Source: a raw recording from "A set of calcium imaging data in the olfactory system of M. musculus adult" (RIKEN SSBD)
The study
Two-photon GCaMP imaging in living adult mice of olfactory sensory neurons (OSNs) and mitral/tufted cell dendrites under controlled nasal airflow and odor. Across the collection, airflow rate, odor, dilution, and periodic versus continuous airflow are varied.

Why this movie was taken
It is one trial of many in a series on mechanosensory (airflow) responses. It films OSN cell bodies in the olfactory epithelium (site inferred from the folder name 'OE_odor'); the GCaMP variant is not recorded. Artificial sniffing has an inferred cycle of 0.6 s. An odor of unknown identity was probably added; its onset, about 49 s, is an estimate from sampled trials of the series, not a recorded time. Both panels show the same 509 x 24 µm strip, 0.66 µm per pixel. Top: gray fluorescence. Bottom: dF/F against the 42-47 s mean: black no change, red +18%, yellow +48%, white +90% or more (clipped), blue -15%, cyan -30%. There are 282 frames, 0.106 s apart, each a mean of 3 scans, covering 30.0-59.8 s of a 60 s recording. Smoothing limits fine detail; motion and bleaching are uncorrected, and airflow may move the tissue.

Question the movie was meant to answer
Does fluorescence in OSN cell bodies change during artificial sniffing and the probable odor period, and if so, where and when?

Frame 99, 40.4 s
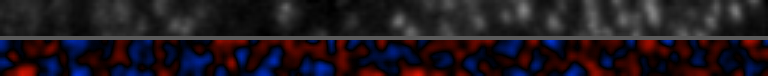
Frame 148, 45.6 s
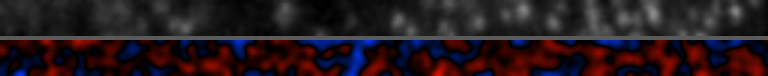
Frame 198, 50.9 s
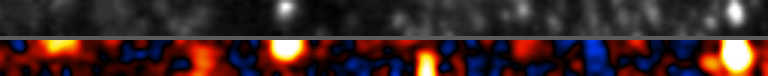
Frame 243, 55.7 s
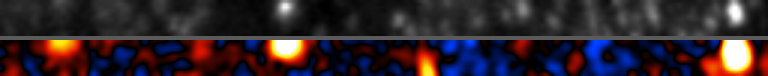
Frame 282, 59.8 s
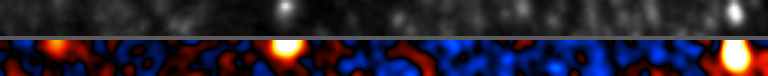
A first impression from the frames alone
Somatic calcium loads in steps, one per artificial sniff, at odor onset. The crowded-end soma jumps at about 48.5, 49.2 and 49.8 s, spaced by the 0.6 s cycle, and the edge patch steps with it. The earlier notes record the same steps in the companion trial. Odor carried in by each sniff probably triggers a separate spike burst, and slow somatic calcium and GCaMP decay add the bursts together. The strip-wide fluctuation shares the timing but is much smaller. It could still scale with a brightened soma, so the steps are not purely neural by proof.

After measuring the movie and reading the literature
Most of the sniff-timed 'steps' are image flicker
When the probable odor arrives, a few smell-sensing cells brighten in what looks like a staircase timed to the artificial sniffs, but most or all of the steps disappear once the sniff-timed flicker that the image already showed before the odor is divided out.

At the probable odor onset several olfactory sensory neuron cell bodies brighten from about 48.5 s. The first reader saw the brightest climb in jumps one artificial sniff apart and proposed a separate spike burst per sniff, summed by slow calcium.

The decisive experiments (airflow command, continuous airflow, changed sniff frequency) are not available, and true steps would share the phase of the image's own flicker. What follows therefore rests on how strongly each cell follows that flicker.

The jumps are in the uncorrected pixels. The right soma rises at about 48.5, 49.1 and 49.7 s with dips between, in 2 of 2 trials, and unclipped pixels around it agree. The third jump is compressed by display white. The edge patch is too noisy to be a second good example.

The strip flickers at 0.600 s before any odor, including pixels that never respond (SD about 4%), with stable phase. The right soma follows it with about 2.5 times the average gain. Such a multiplicative flicker on a cell that brightens three- or fourfold produces apparent steps by itself.

Dividing it out, with each cell's gain fixed before odor, turns the staircases into near-straight ramps. In 14 of 14 ROI-trials the remaining 0.6 s component is within what a smooth ramp would give. Only 8 of these 14 had the power to reveal full-depth steps in at least 90% of draws; the other six say little. In the four unclipped flank trials no positive step component remains.

One measurement speaks against a complete correction. The right soma's flank follows the flicker less after odor than before, and with the later gain about a quarter of full step depth is left, close to but below the null's 95% level. Shallow or slow sniff-locked steps are thus not excluded.

The named refutation, loss after brightness-scaled subtraction, has therefore largely occurred: most of the visible staircase is flicker on a smooth rise (about 0.82). The flicker's cause is untested. Lateral movement is tiny (about 0.04 um), leaving axial motion, illumination or a real airflow signal. Averaging three scans per frame could blur steps but not create them.

Breath-locked somatic responses in these neurons are known (PMC9354957), and inhalation-linked transients at their terminals too (PMC6597857), so nothing biological is left as new. The likely source (Iwata 2017, inferred from citations) could not be opened, and the record has no paper text. In these two trials, sniff-by-sniff analysis needs a gain-scaled correction for each cell.

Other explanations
1. Full-depth calcium steps per sniff (rise 0.2 s or less): the four unclipped flank trials have 0.90-1.00 power against these and none exceeds the null with either gain. About 0.04.
2. Shallow or slow steps under the flicker: not excluded. For a 0.5 s rise, power is 0.23-0.93 in flanks and 0.03-0.24 in mid, edge and x~710. With the post-odor gain the right flank allows up to a quarter of full depth. About 0.12 that such a component contributes measurably.
3. Mechanosensory (airflow) calcium in the 0.6 s fluctuation itself: open; it would predate odor. Gain differences (about 0.4-1.4 along the strip, about 2.5 in the right soma) fit uneven axial motion or neural modulation.
4. Clipping or display scaling alone: rejected, since unclipped flanks show the steps uncorrected.
5. Averaging: each frame is a mean of 3 scans (0.106 s) with light smoothing; this could blur true steps but cannot create a 0.6 s staircase (about 5.7 frames per cycle; inference). Showing only 30-60 s does not affect it.

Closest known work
Nearest opened: PMC9354957 (passages): OSN somata in vivo; in awake mice responses lock to individual respiration cycles (Fig. 3F), with motion correction. Same: sniff-locked somatic OSN signals in the epithelium. Differs: natural breathing; no onset staircase in passages read. What is left as new here: nothing biological, only a caution about flicker.
PMC6597857 (passages): artificial inhalation at 0.25 Hz gives simple OSN-terminal transients after each inhalation. Differs: bulb terminals, slow rate.
PMC7378796 (passages): OSN inputs lock to sniffs, anaesthetised and awake. Differs: bulb glomeruli.
PMC7335155 (passages): OSN somata odor responses with diverse kinetics. Differs: no per-sniff analysis in passages read.
PMC7318612 (not opened; abstract opening): axial-motion artefacts and correction. Same kind of problem; differs: behaving mice, synapses.
PMC8260259: not in the open collection.

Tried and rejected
- Central ROI of the bright soma alone: display white reached from frame 181, so unclipped flanks were added.
- Post-odor gain for the right centre (0.22-0.28): invalid, because clipping suppresses it. For unclipped flanks it was run as a check and reported, since it partly speaks against full correction.
- Edge, mid and x~710 ROIs as independent evidence: underpowered.
- Lateral shift as the cause: too small; a first attempt failed on a software argument.
- The p values use about 30 overlapping pre-odor windows per ROI, so they are approximate.

